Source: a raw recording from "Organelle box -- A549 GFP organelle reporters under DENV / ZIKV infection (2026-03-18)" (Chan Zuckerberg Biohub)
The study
Live human A549 lung adenocarcinoma cells, each well carrying one GFP-tagged organelle marker, are imaged every 6 h on a spinning-disk confocal after dengue virus, Zika virus or no virus. The collection allows organelles and cell shape to be compared across these conditions.

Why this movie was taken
It is one of 9 Zika fields with this marker, all from well D4; fields may overlap and are not independent replicates. Dengue (well C4) and uninfected (A4, B4) fields share its layout and contrast. Left: GFP-tagged ATG101, a marker for autophagosome formation sites, as a maximum projection that may not span the cells' whole depth (gamma 0.7; the brightest parts can saturate). Right: label-free phase, one plane, reconstructed from brightfield. Scale 0.353 µm per pixel. There are only 4 frames, at 0, 6, 12 and 18 h after the first; virus was added a few hours before filming, at an unstated dose. No channel shows which cells are infected. Cells can move, divide or detach unseen between frames, and bleaching, drift and focus are uncorrected. The field was not chosen for what it shows.

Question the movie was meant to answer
In a well given Zika virus, do the ATG101 signal and the cells' number, shape or texture change over 18 h, or stay much the same?

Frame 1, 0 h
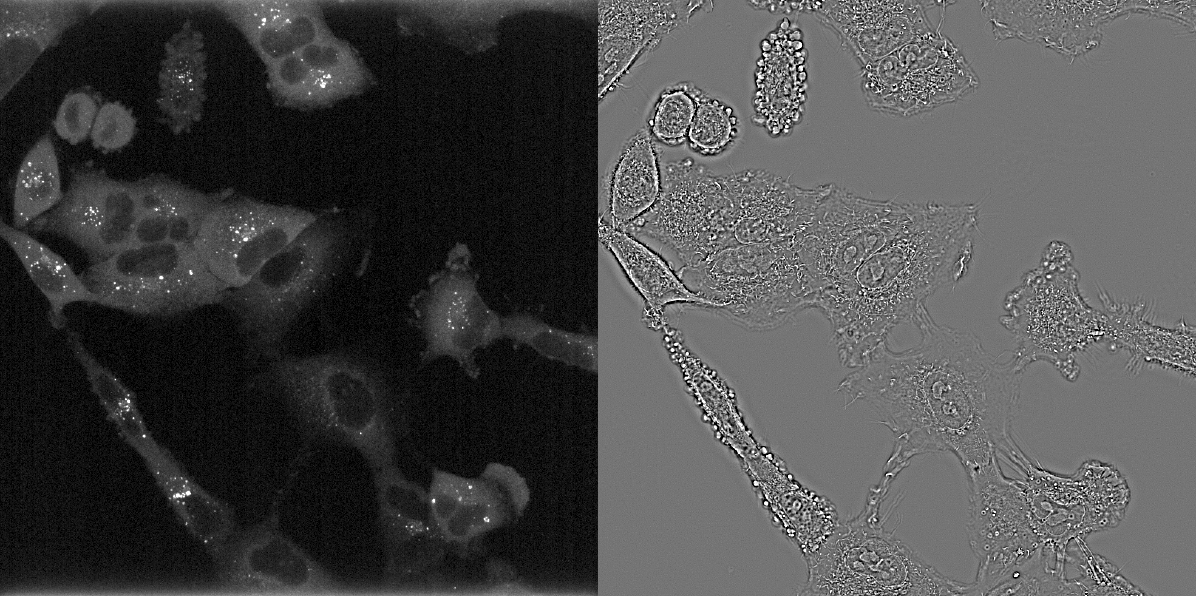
These A549 cells carry GFP-tagged ATG101, a subunit of the ULK1 complex (with ULK1, ATG13 and FIP200) that starts autophagy. In other work, the complex is mostly cytosolic in well-fed cells, restrained by mTORC1; when that brake lifts, it gathers at ER sites where autophagosomes form. Zika also uses the ER, remodelling it into replication compartments, and its proteins have been reported both to induce autophagy (PMC8538649) and to block ER-phagy (PMC13392929). The experiment asks whether exposure to virus shifts ATG101 or cell condition.

Most ATG101 is now spread through the cytosol and largely excluded from nuclei, but many cells also hold bright puncta, often clustered beside the nucleus. Some may be initiation sites; the largest could equally be aggregates of tagged protein or autofluorescent lysosomes, and one time point cannot show autophagic flux. Cytosolic signal differs between neighbours, probably reflecting expression and cell thickness.

The sparse culture is mixed in form: broad, adherent cells in contact, and a touching rounded pair with few puncta, possibly recent daughters. Blebbing is common among the poorly spread cells: one isolated cell is heavily blebbed all over, the slender cells trailing from the main island bleb along their sides, and a contracted cell across the gap blebs at its margin. Since virus was added hours earlier, this is not a pre-infection baseline, and neither puncta nor blebbing identifies infected cells.

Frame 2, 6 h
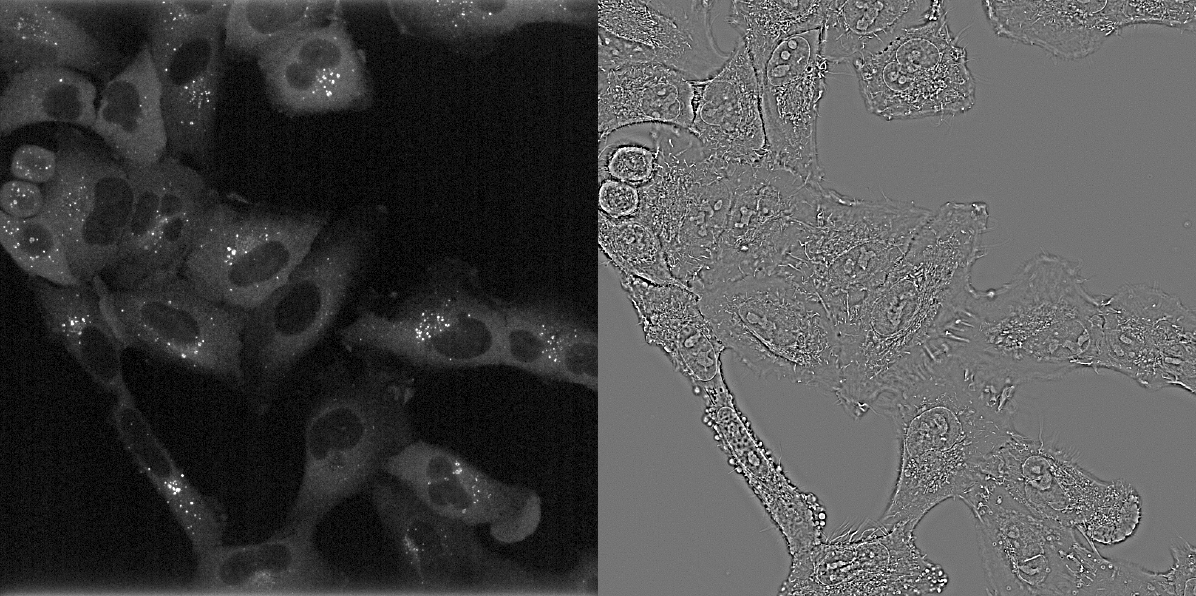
Over these 6 h the cells mostly spread and joined up rather than deteriorating. Where the touching rounded pair sat, two flattened neighbours now lie side by side, still with few ATG101 puncta. This supports the earlier guess that they were recent daughters re-adhering after division, although identity across the gap is inferred. Their nuclei now stand out as ATG101-poor, probably because flattening leaves less cytosol above and below them in the projection.

The heavily blebbed cell has probably become the elongated, adherent cell in the same area, and the blebbing cell across the gap also appears to have flattened. If so, their blebbing was reversible, not terminal apoptosis. A new small, rounded pair with puncta lies beside the main island; it could be daughters or detaching cells.

ATG101 remains largely cytosolic with juxtanuclear puncta that vary between cells, so no culture-wide recruitment is evident. Unchanged puncta would not exclude infection or altered flux.

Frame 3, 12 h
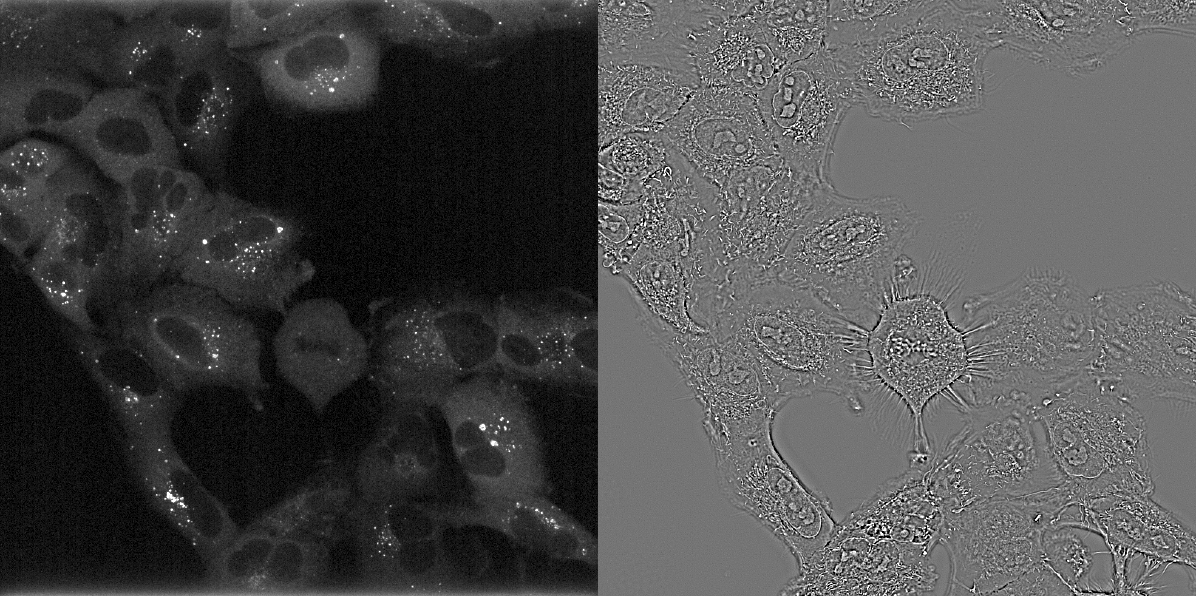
One cell has entered mitosis, so at least part of this virus-exposed culture is still cycling. It has rounded up between the islands, held by retraction fibres to its former footprint, and ATG101 is excluded from a central bar, probably chromosomes aligned at metaphase. At 6 h two flat, puncta-poor cells lay near this spot, and either could be its earlier form; a dim cell now below it has a notched nucleus cupping a fine ATG101 patch, much as one of those two did. How mitosis affects autophagy is disputed: CDK1 has been reported to take over from mTORC1 and repress autophagosome formation (PMC7138195), but also to phosphorylate ULK1 and ATG13 and promote mitotic autophagy, although both proteins were diffuse in mitotic cells (PMC7282624). This cell's near-absence of puncta may simply predate division.

The small rounded pair beside the main island is gone, and flatter, puncta-bearing cells occupy its place, favouring daughters re-spreading over detachment. The slender cell has also broadened and lost the blebs that lined it at 0 and 6 h, so its blebbing was reversible.

ATG101 puncta change in opposite directions in neighbours: one apparently persisting cell's tight juxtanuclear cluster has become smaller, scattered, dimmer spots, while the adjacent cell with two nuclear profiles now has larger, brighter bodies, perhaps aggregates or lysosomes. This argues against a uniform response to virus, although infection may differ between cells.

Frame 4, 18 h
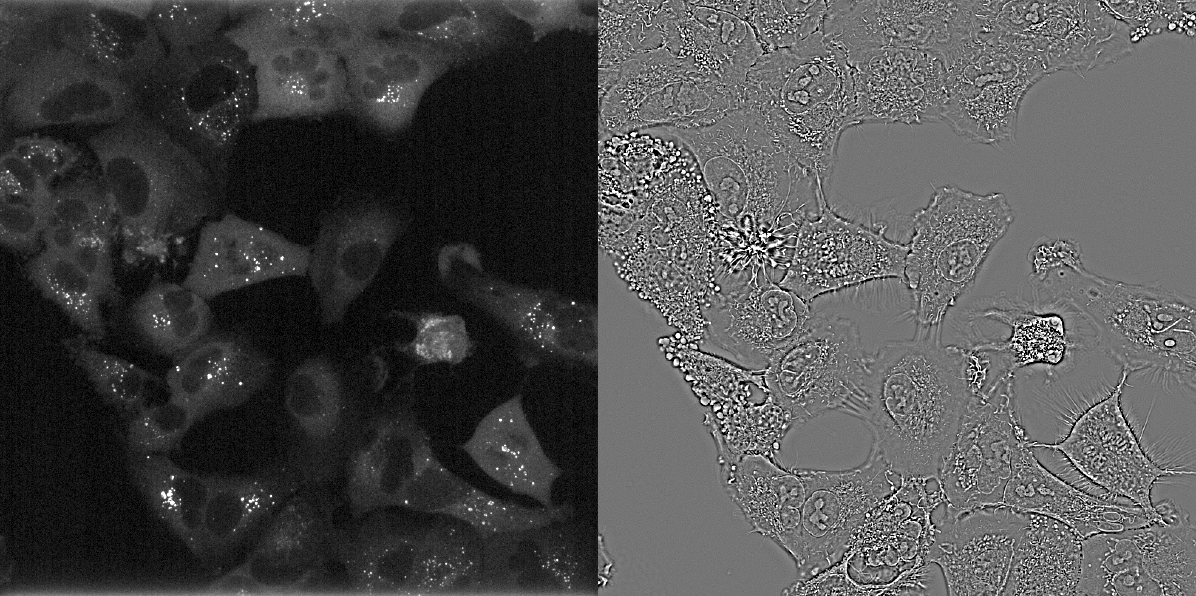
The culture now shows growth and damage side by side. The metaphase cell has probably divided: two flat, puncta-poor cells with single ATG101-poor nuclei lie on either side of its former position, together holding about as much ATG101 signal as it did. The slender cell has probably divided too: two rounder nuclei now lie where it had one long nucleus, each with its own ATG101 cluster. At the upper margin, two bright neighbours with strongly lobed or multiple nuclei replace one bright cell. Their combined ATG101 is at least 1.4 times that cell's, and another bright cell lay just above it at 12 h, so movement into view is as likely as division.

Other cells have contracted, opening gaps; the cell with large ATG101 bodies has shrunk by about a third but keeps them. One cell in the island across the gap, probably the broad one with fine puncta at 12 h, has collapsed into a dense, angular body with intense, patchy ATG101 and no clear nuclear exclusion. It is probably dying. If that identity is right, it covers about a third of its earlier area and holds no more total ATG101, so compaction is enough to explain its brightness. A spiky remnant lies in the main island, whose outer edge now blebs heavily. Late viral cytopathic effect is possible, but stress or ordinary death would look alike, and earlier blebbing seemed reversible.

Most surviving cells keep cytosolic ATG101 with variable puncta, so the damage comes without culture-wide ATG101 recruitment. These frames alone cannot attribute it to Zika.

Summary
ATG101 belongs to the ULK1 complex, which is largely cytosolic in fed cells and gathers at ER sites to start autophagosomes. Throughout the movie, most A549 cells kept cytosolic, nucleus-excluded ATG101 plus puncta, often juxtanuclear. Those puncta may be initiation sites, aggregates or lysosomes.

At 0 h the culture was sparse, with flat, slender, rounded and blebbed cells. By 6 h the rounded pair and some blebbed cells had probably flattened, and neighbours joined up; the slender cell lost its blebs by 12 h. At 12 h one cell was in mitosis, probably metaphase, with ATG101 excluded from its chromosomes and almost no puncta. By 18 h it had probably divided, and the slender cell probably had too; the bright upper pair may be daughters or a cell that moved in. In the same frame, one cell had collapsed into a dense, ATG101-bright body, a spiky remnant lay in the main island, the island's edge blebbed and some contacts had opened. Growth and local damage therefore coincided, without a shared ATG101 response. Identities across 6 h gaps are inferred.

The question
Partly answered. ATG101 distribution stays broadly similar across all four frames. Individual cells change, but in different directions (6 to 12 h), and compaction is enough to explain the brightest cell at 18 h. Cells cover about 29, 40, 46 and 46% of the field, so spreading stalls in the last interval despite probable divisions. Shape and texture change more: spreading by 6 h, then contraction, blebbing and probable death in some cells at 18 h.

Three uninfected fields from two other wells give a partial comparison. Their cells also bleb, divide and carry juxtanuclear puncta, but cell cover still grows strongly from 12 to 18 h, and their final frames lack the widespread contraction and blebbing seen here. Two further Zika fields show milder rough texture and blebbing. Puncta per cell area are similar at 0 h; by 18 h they are lower in every uninfected field than in every Zika field examined, mainly because uninfected cells spread without adding puncta in proportion. The brightest puncta were already denser in the Zika well at 0 h. Zika-exposed A549 cells have been reported to start losing adhesion near 24 h at a high dose (PMC9431523), so early cytopathic effect is plausible. With one Zika well, no infection marker and no pre-virus frame, a well effect cannot be excluded.

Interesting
1. *Puncta may be shared at division.* At 18 h, two adjacent nuclei in the lower part of the main island have ATG101 clusters on their outer sides, where a slender cell held one cluster at 12 h. Their combined signal is close to that cell's, as expected of daughters. They may inherit long-lived bodies or rebuild them. Moderate to low confidence; image every 10 min with LC3, LAMP1 and centrosome markers.

2. *Several cells have multiple or lobed nuclear profiles.* These are present from 0 h and in the bright upper pair at 18 h. Uninfected cells with the same tag show them too, also from 0 h, so Zika is not needed. Failed cytokinesis, A549 aneuploidy or tagging remain possible; score DNA and membrane labels in untagged and tagged uninfected wells.

3. *Two damaged cells differ in ATG101.* At 18 h, the dense body is bright, whereas the spiky remnant is dim and patchy. The dense body has kept much of the total signal of its probable precursor, so it may not have leaked; the remnant may have leaked cytosol, or simply expressed less. Low confidence; add a membrane-impermeant dye, a caspase reporter and viral antigen staining.

